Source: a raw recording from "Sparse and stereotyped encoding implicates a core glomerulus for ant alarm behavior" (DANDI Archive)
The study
The authors image odour-evoked calcium in the antennal lobe, the brain's first smell centre, of living clonal raider ants (Ooceraea biroi), to ask how alarm pheromones are represented across glomeruli and how alike this is between individuals.

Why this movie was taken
It is one of many recordings in the unilateral alarm pheromone set, in which ants received different odours, concentrations and a paraffin oil control; it was not chosen for what it shows and may be uneventful. A worker (line B, ObirOrco-QF2, 15xQUAS-GCaMP6s, ie1-DsRed; 98-104 days into adulthood) receives 0.75% 4-methyl-3-heptanol, an alarm pheromone, from 2.3 to 7.3 s. GCaMP6s in olfactory sensory neuron axons brightens as calcium rises. Right antennal lobe; up lateral, right anterior, though the picture may be rotated or mirrored. Two-photon, 0.83 volumes/s, 40 frames, 0 to 47.18 s, 0.385 µm per pixel. Left: fluorescence, dim planes brightened. Right: largest dF/F over the first two volumes, black 0% or less to white +150%; falls are not shown. Both are maximum projections of 8 of 33 planes (35-140 µm deep), so depth is lost. Sideways movement was corrected; bleaching and depth drift were not, and movement can cause speckle, patches or bright edges at right.

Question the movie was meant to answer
Does calcium in the antennal lobe change around the odour, and if so where, when and for how long?

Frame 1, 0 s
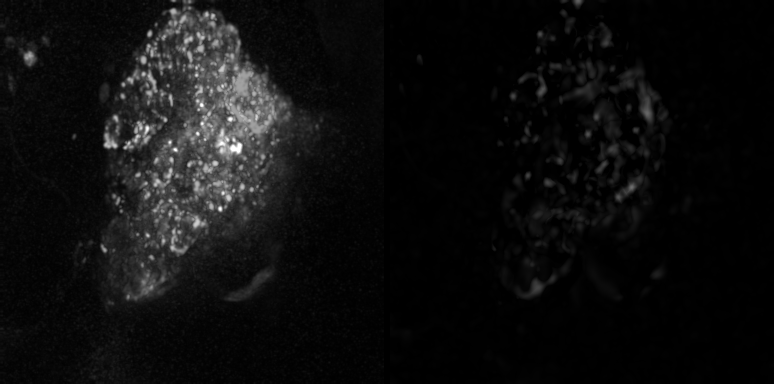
The antennal lobe is where olfactory sensory neurons from the antenna deliver their messages. In insects generally, each neuron makes Orco plus one tuned odorant receptor, and axons from neurons sharing that receptor converge on one glomerulus, where they synapse onto projection neurons and local interneurons. Ants have expanded this system to hundreds of glomeruli. Here the Orco driver puts GCaMP6s only in the sensory axons, so the signal reports calcium entering their terminals as spikes arrive, the input to the lobe rather than its output. The experiment asks which glomeruli a nestmate danger signal, 4-methyl-3-heptanol, recruits, and for how long.

At 0 s no odour has been delivered, and the axons are at rest. The labelled arbors fill the lobe with a dim, grainy neuropil in which rounded glomerular outlines are partly visible. The many bright puncta are probably axonal swellings or dense terminals, though autofluorescent granules could contribute; their resting brightness does not by itself mean activity. The change map holds only faint specks, arcs and thin edges, with no glomerulus filled evenly. Because this volume helps set the baseline, that weak pattern probably reflects small movements and noise rather than an organised calcium response.

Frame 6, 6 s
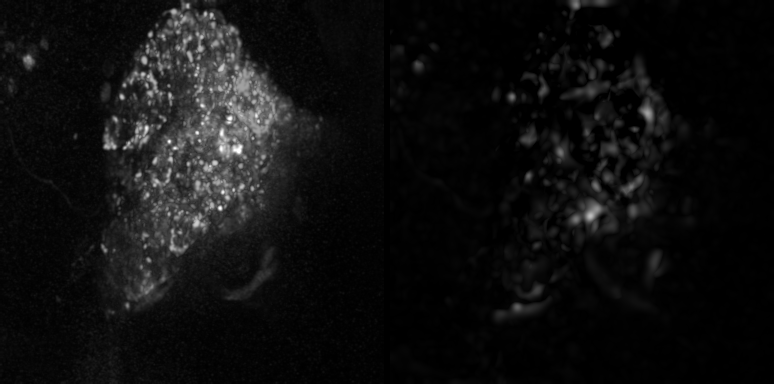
From 4 to 6 s, during the odour pulse, two small regions of sensory terminals brighten at about the right time for a response. The first is a narrow strip on the lobe's anterior rim, about 10 by 5 µm: near baseline at 1 and 2 s, it rises about 45% at 4 s, just over 1 s after the odour starts, and about 70% at 5 and 6 s. The second is a compact medial patch about 7 µm across, absent at 5 s and up about 85% at 6 s. If real, these rises would mean that axons carrying receptors sensitive to 4-methyl-3-heptanol are firing and calcium is entering their terminals. The rim's delay would suit odour travel plus the sensor's rise; the medial patch is late for receptor neurons.

The evidence is still weak. The same rim strip was raised about 40% at 0 s, before any odour, and it is elongated along the lobe's margin. A thin fibre posterior to the lobe, faint at 0 s, comes clearly into view at 5 s while the brightest central puncta fade, which suggests the tissue has shifted in depth. A response should outlast that shift.

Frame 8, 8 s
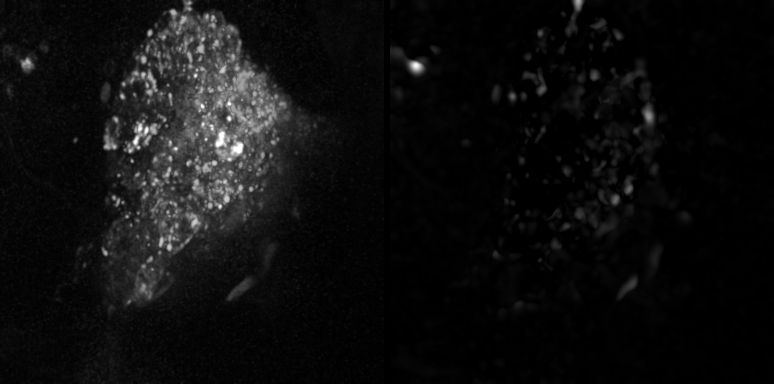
The lobe shows no convincing calcium response by 8 s, just after the odour ends, but one candidate has not gone. The anterior-rim strip peaks at 7 s, about 84% above baseline as the pulse ends, and is still near 60% at 8 s, a time course that odour-driven axons could follow. The medial patch has not held up: it weakens at 7 s and is essentially gone at 8 s. As it goes, the thin posterior fibre fades and the bright central puncta return, so the tissue has probably moved back toward its earlier depth. The rim dims in the same volume, and it has risen and fallen with that fibre since 0 s, so movement is the likelier cause of both. GCaMP6s usually takes a second or more to dim as calcium is cleared, so a brief real response cannot be excluded. Muscle or haemolymph pumping could shift the brain this way.

A compact spot posterior to the lobe, weakly raised at 4 s, flares at 7 s and is still raised at 8 s. It was already fluorescent and lies outside the glomeruli, so it is not evidence of odour input; it may be moving separately from the lobe.

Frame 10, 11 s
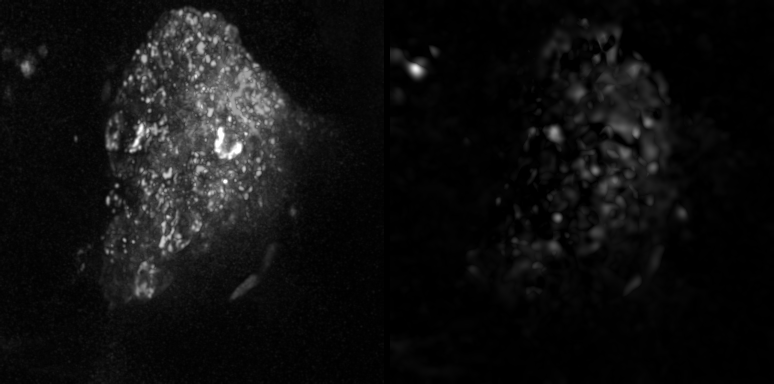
The lobe still shows no clear odour-driven input. At 10 s, nearly 3 s after the odour ended, the sensory terminals are about as quiet as before the pulse. The anterior-rim signal falls from near 60% at 8 s to baseline at 10 s, within one volume and as the posterior fibre disappears, which fits tissue sliding back better than GCaMP6s dimming. At 11 s weak rises appear abruptly across much of the lobe, mixed with dark gaps. In the same volume, the bright central terminals become a hook-shaped cluster and a ring-like glomerular outline sharpens at the medial-posterior end. Such simultaneous reshaping suggests that the brain moved in depth, bringing different parts of the arbors into view, rather than that many receptor types fired together.

One smoother patch in the anterior lobe, beside the hook, deserves watching, because it is faint at 10 s and about 40% above baseline in the same place at 11 s. A late calcium rise, perhaps from lingering odour, remains possible, but it would need to outlast the movement. The spot posterior to the lobe stays raised independently.

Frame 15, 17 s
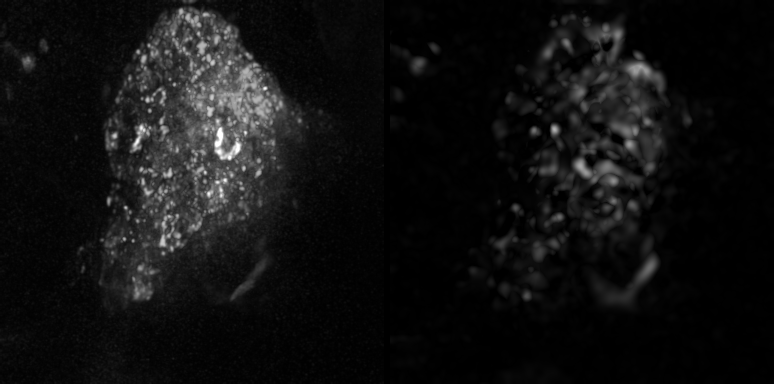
Parts of the lobe are still moving in depth, and no glomerulus shows a clear late response to the alarm pheromone. From 11 to 17 s, curved rises in the central-medial lobe strengthen at 15 s, weaken at 16 s and return at 17 s, in step with a fibre anterior-medial to the lobe, distinct from the posterior one. The hook of bright terminals also breaks into a cluster at 15 s and re-forms at 16 s, while the lateral lobe changes little. Calcium in unrelated axons would have no reason to follow that fibre, so repeated tissue displacement, perhaps from muscle or haemolymph pumping, is more likely.

The anterior patch beside the hook stays 35 to 50% above baseline in every volume except 15 s, when it halves as the hook breaks. A patch at the anterior-lateral edge is already present at 11 s and reaches about 60 to 75% from 13 to 17 s, including 15 s. Both begin about 3 to 4 s after the odour ended, as the hook forms. They persist better than the rest, but a lasting shift in depth would also hold them up, and the second hugs the lobe's margin. The posterior spot no longer stays raised; it flickers from volume to volume.

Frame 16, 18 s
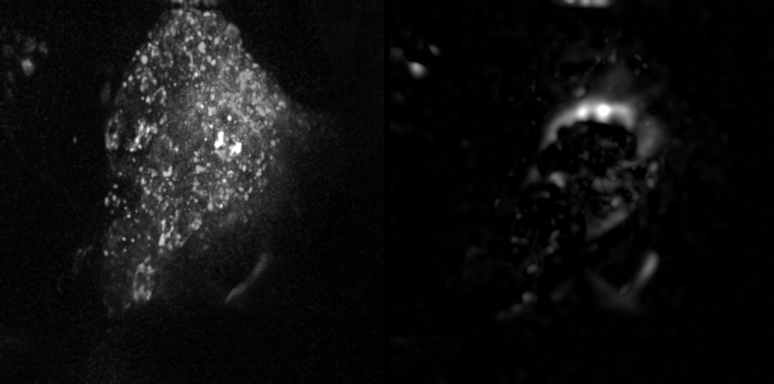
At 18 s one part of the lobe probably shifts sharply while the rest swings back toward its resting position, and I see no sign that sensory axons have begun a late response. A smooth crescent, about 100% above baseline, appears within one volume across the lateral part of the lobe, with a thin weaker strip along the anterior-medial margin and almost nothing between. The GCaMP6s picture shows no matching bright arc. That is what a curved tissue boundary would produce by sliding, in one or a few dim planes, into dim or unlabelled space. Elsewhere the patchwork disappears and the bright central hook breaks into blobs, as in the early volumes. A strip lights at the field's lateral border, also consistent with movement.

Two intense spots in the crescent are roughly glomerulus-sized, so calcium there cannot be excluded, but they arrive nearly 11 s after the odour ended and would need to persist. The anterior-lateral patch disappears in this same volume and the anterior patch beside the hook falls to about 10%, which favours movement for both.

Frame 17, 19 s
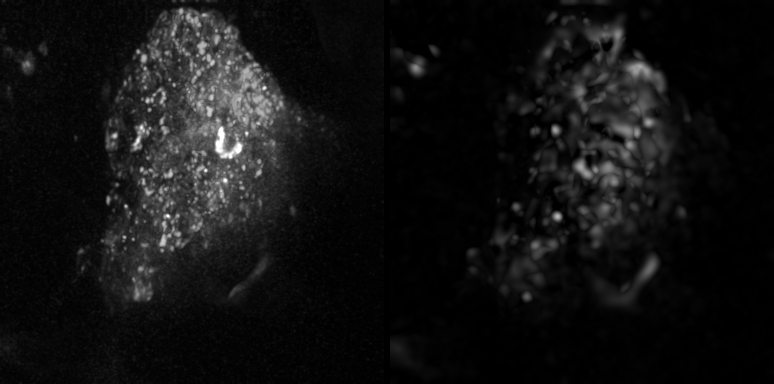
The sensory axons were probably not firing in the crescent seen at 18 s: by 19 s it has gone, along with its two intense spots. GCaMP6s normally dims over a second or more, so losing so strong a rise within one volume fits tissue sliding back better than terminals clearing calcium.

In its place, weak rises cover most of the lobe as a patchwork of blobs and curved strips split by dark gaps, while the central terminals change from blobs back to a hook. Olfactory input should instead fill particular glomeruli smoothly, so the arbors have probably shifted against their baseline position again. The anterior-medial fibre outside the lobe stays raised as the hook re-forms, which suggests the brain is tilting or deforming, not simply moving up and down.

The anterior-lateral patch and the anterior patch beside the hook both return where they were before 18 s. Returning together with the hook still favours movement, though a small late calcium rise hidden in the patchwork cannot be excluded.

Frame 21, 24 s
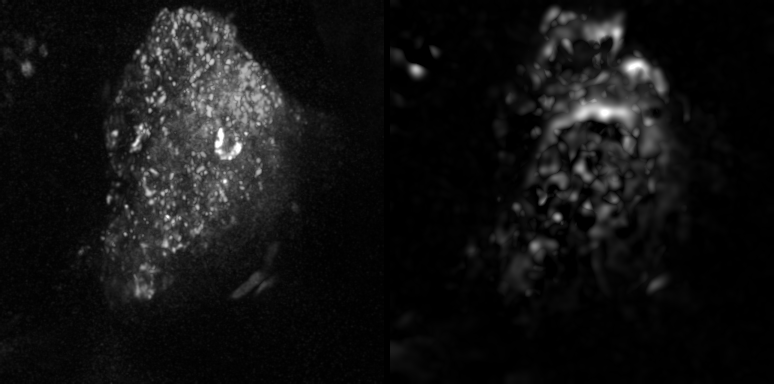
At 24 s, nearly 17 s after the odour ended, one part of the lobe probably shifts again while most of it holds its hooked pose, and the sensory axons still show no clear response. From 19 to 23 s the lobe keeps its patchwork of weak rises, but a cluster of medial terminals brightens at 22 and 23 s while the anterior-medial fibre outside the lobe strengthens, then fades at 24 s as the fibre changes shape. In that same volume a smooth, intense arc spans the lateral half of the lobe, with no bright arc of GCaMP6s to match. It lies where the crescent did at 18 s, although the hook was broken then and is intact now, so it does not mark one pose of the whole brain. The patch just medial to it dims as it appears. A curved boundary sliding in one or a few dim planes explains this better than calcium, which should fill rounded glomeruli.

The anterior-lateral patch has lasted from 19 to 24 s and more than doubles in this volume, to over 100% above baseline, as the lobe's lateral tip brightens too. That jump is probably displacement, but a small sustained calcium component remains possible.

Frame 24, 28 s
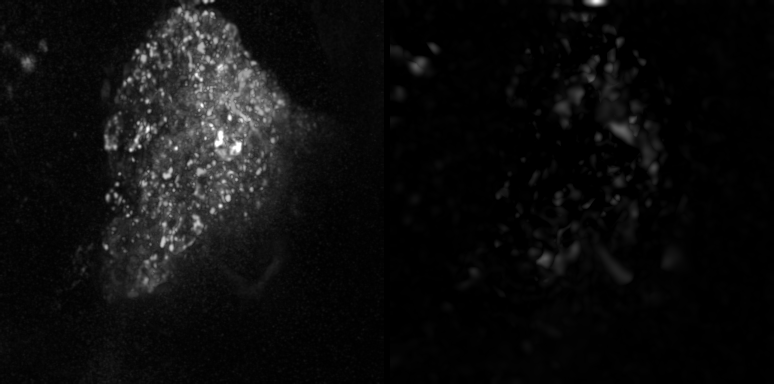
The brain has probably swung back close to its resting position by 28 s, and most of the late signals I was watching leave with the movement. Within one volume the lobe-wide patchwork, the arc and the anterior-lateral patch all collapse, while the central hook breaks into blobs, as in the early volumes, and the anterior-medial fibre outside the lobe fades to a thin, bent trace. GCaMP6s would not dim in unrelated axons all at once and in step with that change, so tissue realignment explains this better than calcium clearance.

The arc itself vanished at 25 s and returned about as strong at 27 s, with the hook intact throughout, too fast for repeated calcium transients. The anterior-lateral patch stayed bright at 25 s without the arc, so the two can change separately, but its loss here weakens the sustained-calcium reading.

The anterior patch is the exception. A smooth streak beside the hook is still about 40% above baseline, much as before, so the change of pose does not remove it. A lasting residual shift or a small sustained calcium rise could both leave it. A spot also flares at the field's lateral border, probably tissue sliding into view. Elsewhere, some 20 s after the odour, the sensory axons look quiet.

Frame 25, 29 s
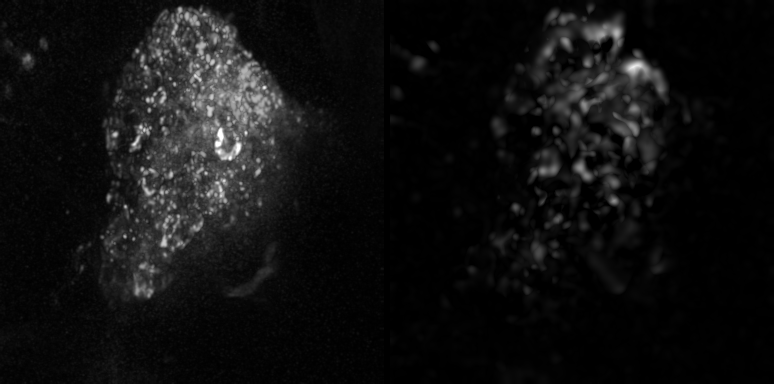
The brain has left its near-resting position again by 29 s, so the quiet at 28 s was only a brief return. The sensory axons still show no separable response, almost 22 s after the odour. Within one volume the central terminals change from blobs back to a hook, the fibre outside the lobe thickens and changes shape, and a ring-like outline sharpens at the medial-posterior end. The patchwork of weak rises returns with them, strongest in the lateral and anterior parts of the lobe and split by dark gaps, as expected when terminals shift against their baseline position.

The anterior-lateral patch comes back too, as a curved cap along the margin. It left when the hook broke up and returned as the hook re-formed, so it probably depends on the brain's pose, which further weakens the sustained-calcium reading. The anterior streak persists, but it narrows and changes outline, unlike a glomerulus filling evenly. A small calcium change beneath this movement cannot be excluded.

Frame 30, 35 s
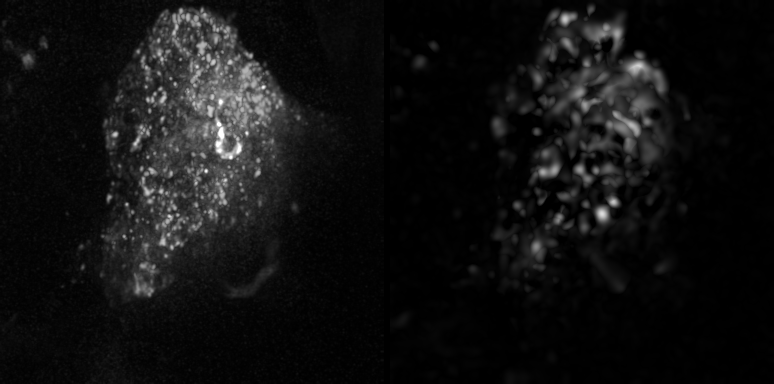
The brain seems to settle into a displaced pose from 29 to 35 s, and the sensory axons show no lobe-wide response. The central terminals stay hooked in every volume, and the patchwork of rises keeps much the same layout, as a lasting shift against baseline would produce. The anterior streak also holds its outline, beside the hook, so it is probably those bright terminals displaced. The anterior-lateral patch fades after 29 s and brightens again at 35 s.

One stronger candidate appears. A compact, round rise near the medial margin of the lobe, at a site only weakly raised before, jumps to about 100% above baseline at 33 s, dims slightly at 34 s and is bright again at 35 s. It survives while the anterior-medial fibre outside the lobe almost vanishes and returns curved; that fibre can evidently move while the lobe holds its pose. Spontaneous firing in a few axons is possible, but a granule drifting into a dim spot would look similar. Starting about 25 s after the odour ended, it is unlikely to be a direct response.

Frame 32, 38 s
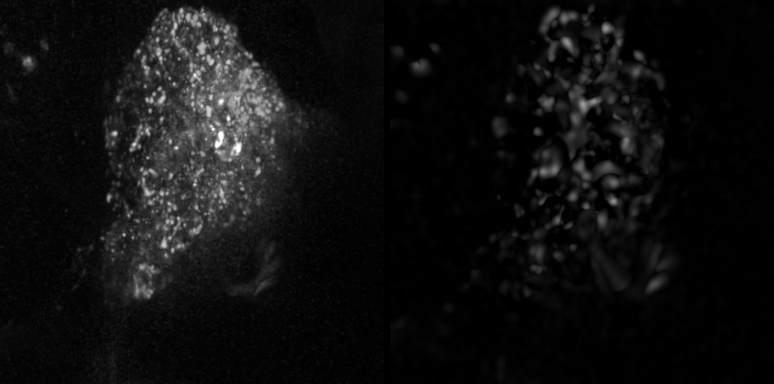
At 38 s only part of the brain leaves its held pose, and the sensory axons show no sustained response some 30 s after the odour ended. The hook of central terminals is intact at 36 s but partly splits at 38 s, and the sharp anterior streak beside it breaks up in the same volume, which supports reading the streak as displaced bright terminals. The lateral and posterior parts of the lobe look almost unchanged, and a central patchwork persists, so the hook region can shift without the rest. A broken hook alone therefore does not mark the baseline pose. The anterior-lateral patch fades to a faint rim.

The round medial rise dims at 36 s and is almost gone at 38 s. It weakens while the hook still holds, and this pace would suit GCaMP6s decay, so brief spontaneous firing remains possible. However, neighbouring medial terminals brighten and rearrange at 36 s, so local movement is at least as likely. The anterior-medial fibre outside the lobe now splits into strands, perhaps muscle or trachea shifting.

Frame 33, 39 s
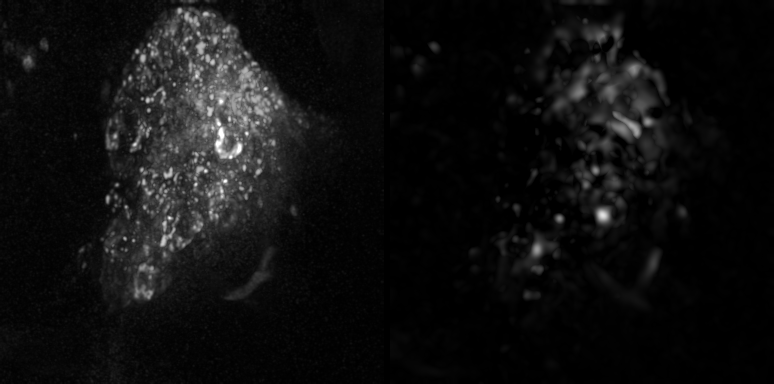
At 39 s the hook region swings back into the displaced pose while the posterior and lateral lobe move toward rest, and the sensory axons still show no separable response, about 31 s after the odour ended. The tissue is therefore probably tilting or deforming rather than moving as one block. Within one volume the central terminals re-form their hook and the anterior streak returns beside it, which supports reading the streak as displaced bright terminals. A ring-like outline sharpens on the lobe's posterior side, and the central patchwork shrinks. The curved anterior-lateral cap strengthens and smoother rises gather in the anterior lobe. Those could hide a small calcium change, but they arrive with the shift.

A compact, round rise flares near the medial margin, at the same site as the one seen from 33 to 35 s and again about 100% above baseline. Its reappearance with the hook makes a granule or terminal moving into a dim spot more likely than the spontaneous firing I left open, although renewed firing there remains possible. The anterior-medial fibre outside the lobe gathers from strands into one curved band, consistent with movement.

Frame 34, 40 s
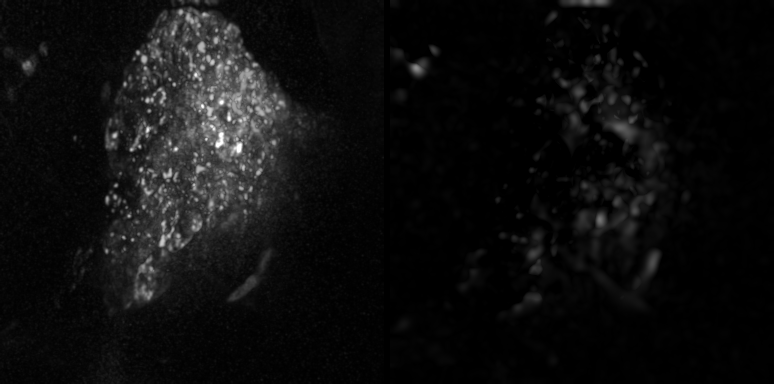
The brain appears to swing out of its hooked pose again by 40 s, and the sensory axons still show no separable response nearly 33 s after the odour ended. Within one volume the central terminals split from a hook into blobs, and the smoother anterior rises and the anterior-lateral cap largely vanish, which ties them again to the brain's pose. The sharp streak gives way to a broader, softer patch that still sits about 40% above baseline, as it did in the blob pose at 28 s, so its shape follows the pose but its rise does not wholly do so. A strip lights at the field's lateral border, as it did at 18 s, when the hook also broke up, so it probably marks tissue sliding into view.

The round medial rise dims to a smaller spot displaced by about 2 µm, among new small rises along the medial side. GCaMP6s decay could contribute to the dimming, but the shift and the simultaneous rearrangement favour a moving granule or terminal. The posterior spot flares while the lobe's rises weaken, consistent with its independent movement.

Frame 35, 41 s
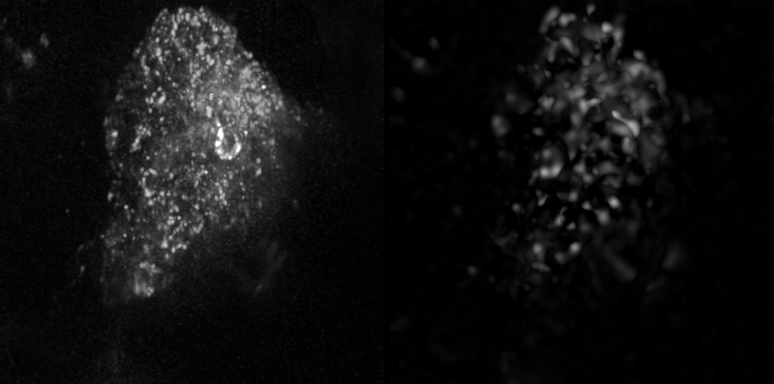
The brain probably swings back into its hooked pose at 41 s, and the sensory axons still show no separable response, almost 34 s after the odour ended. Within one volume the central terminals close from blobs into a hook, the sharp streak returns beside it, and the anterior-lateral cap and lobe-wide patchwork reappear. This repeats the change at 39 s, so these rises again follow the arbors' position rather than firing in many receptor types. The anterior-medial fibre outside the lobe fades from a clear band to faint strands, showing again that it need not move with the lobe.

A rounded, roughly glomerulus-sized rise returns in the posterior lobe, at a site raised by about 30 to 45% in nearly every hooked volume since 21 s and absent in the blob poses at 28 and 40 s. It is the most glomerulus-like signal here, but it is brightest along its medial edge rather than evenly filled, which suits a displaced glomerular border; calcium would need to outlast this pose. The round medial rise remains as a weaker spot at its 39 s site, among rearranged neighbours, further favouring a moving granule or terminal.

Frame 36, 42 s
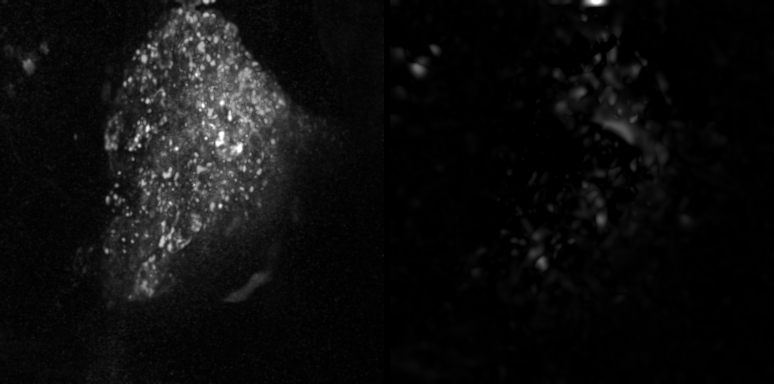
The brain probably swings out of its hooked pose again at 42 s, towards its resting position, and the sensory axons still show no separable response nearly 35 s after the odour ended. Within one volume the central terminals split from a hook into blobs, and most of the patchwork and the anterior-lateral cap fade together. The strip at the field's lateral border flares, as at 40 s. The fibre outside the lobe gathers into a compact band yet shows almost no rise over baseline, so it may be back near its starting place.

The rounded posterior rise fails its test: it vanishes with the pose, too abruptly for typical GCaMP6s decay, so it was probably a displaced glomerular border. In the anterior lobe, the sharp streak again gives way to a smoother band. It is brightest along one crisp edge, which suits a shifted boundary better than an evenly filled glomerulus, though weak calcium there cannot be excluded.

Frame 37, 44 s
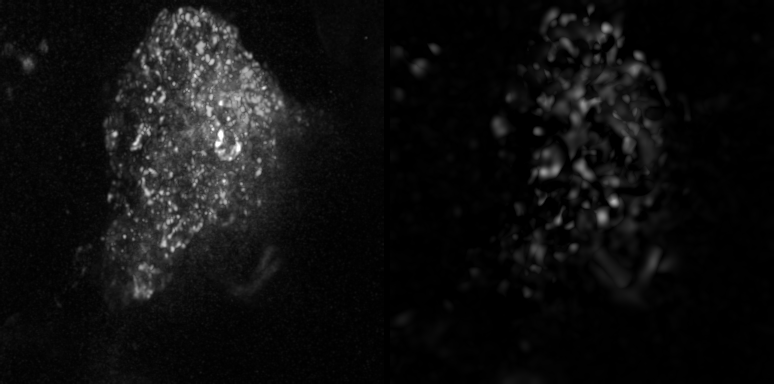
The brain probably swings back into its hooked pose by 44 s, and the sensory axons still show no separable response more than 36 s after the odour ended. The central terminals close from blobs into a hook, ring-like outlines sharpen on the lobe's posterior side, and the patchwork of rises and dark gaps spreads across most of the lobe. The smooth anterior band breaks up in the same volume, which suits a shifted boundary better than GCaMP6s decaying in one glomerulus. The anterior-medial fibre outside the lobe loosens into faint strands, and the strip at the field's lateral border disappears.

The rounded posterior rise returns with the hook, again brightest along its medial edge, which strengthens its reading as a displaced glomerular border. The compact medial spot also brightens, to about 80% above baseline, and moves back by 1 to 2 µm to the site where the round rise flared at 33 and 39 s. In the blob poses at 40 and 42 s it was dimmer and displaced the same way. A small bright structure moving with the tissue explains this best, though weak spontaneous firing there cannot be excluded.

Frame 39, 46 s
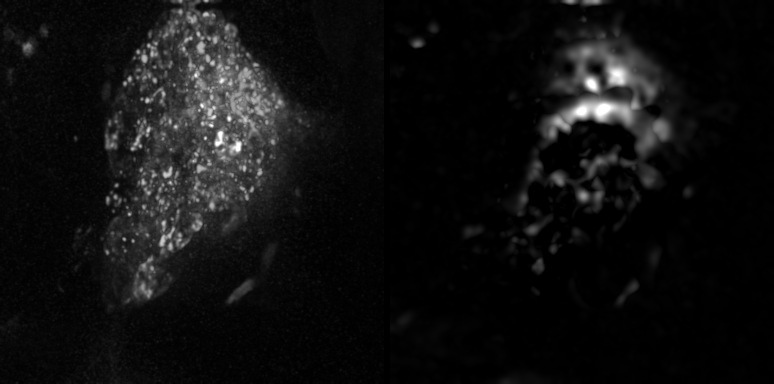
The brain probably makes another large displacement at 46 s, nearly 39 s after the odour ended, and the sensory axons still show no separable response. At 45 s the hook of central terminals holds, the posterior rise fades and the anterior-lateral cap strengthens. One volume later the hook splits into blobs, ring-like outlines sharpen in the posterior-medial lobe, and an intense arc crosses the lateral half with no matching arc of GCaMP6s. The terminals just medial to the arc dim in the fluorescence in the same volume, as expected if labelled tissue slid laterally. The arc lies where those at 18, 24 and 27 s did and follows a curved boundary rather than rounded glomeruli. It accompanied a broken hook at 18 and 46 s but an intact one at 24 and 27 s, so it probably reflects a local shift in one or a few dim planes, not one extreme pose of the whole brain. The strip at the lateral border flares with it.

The compact medial spot is still bright at 45 s and gone at 46 s. That abrupt loss with the hook favours displacement, though weak spontaneous firing before it cannot be excluded. The anterior-medial fibre outside the lobe had already tightened at 45 s, before the arc, so it again moves partly independently.

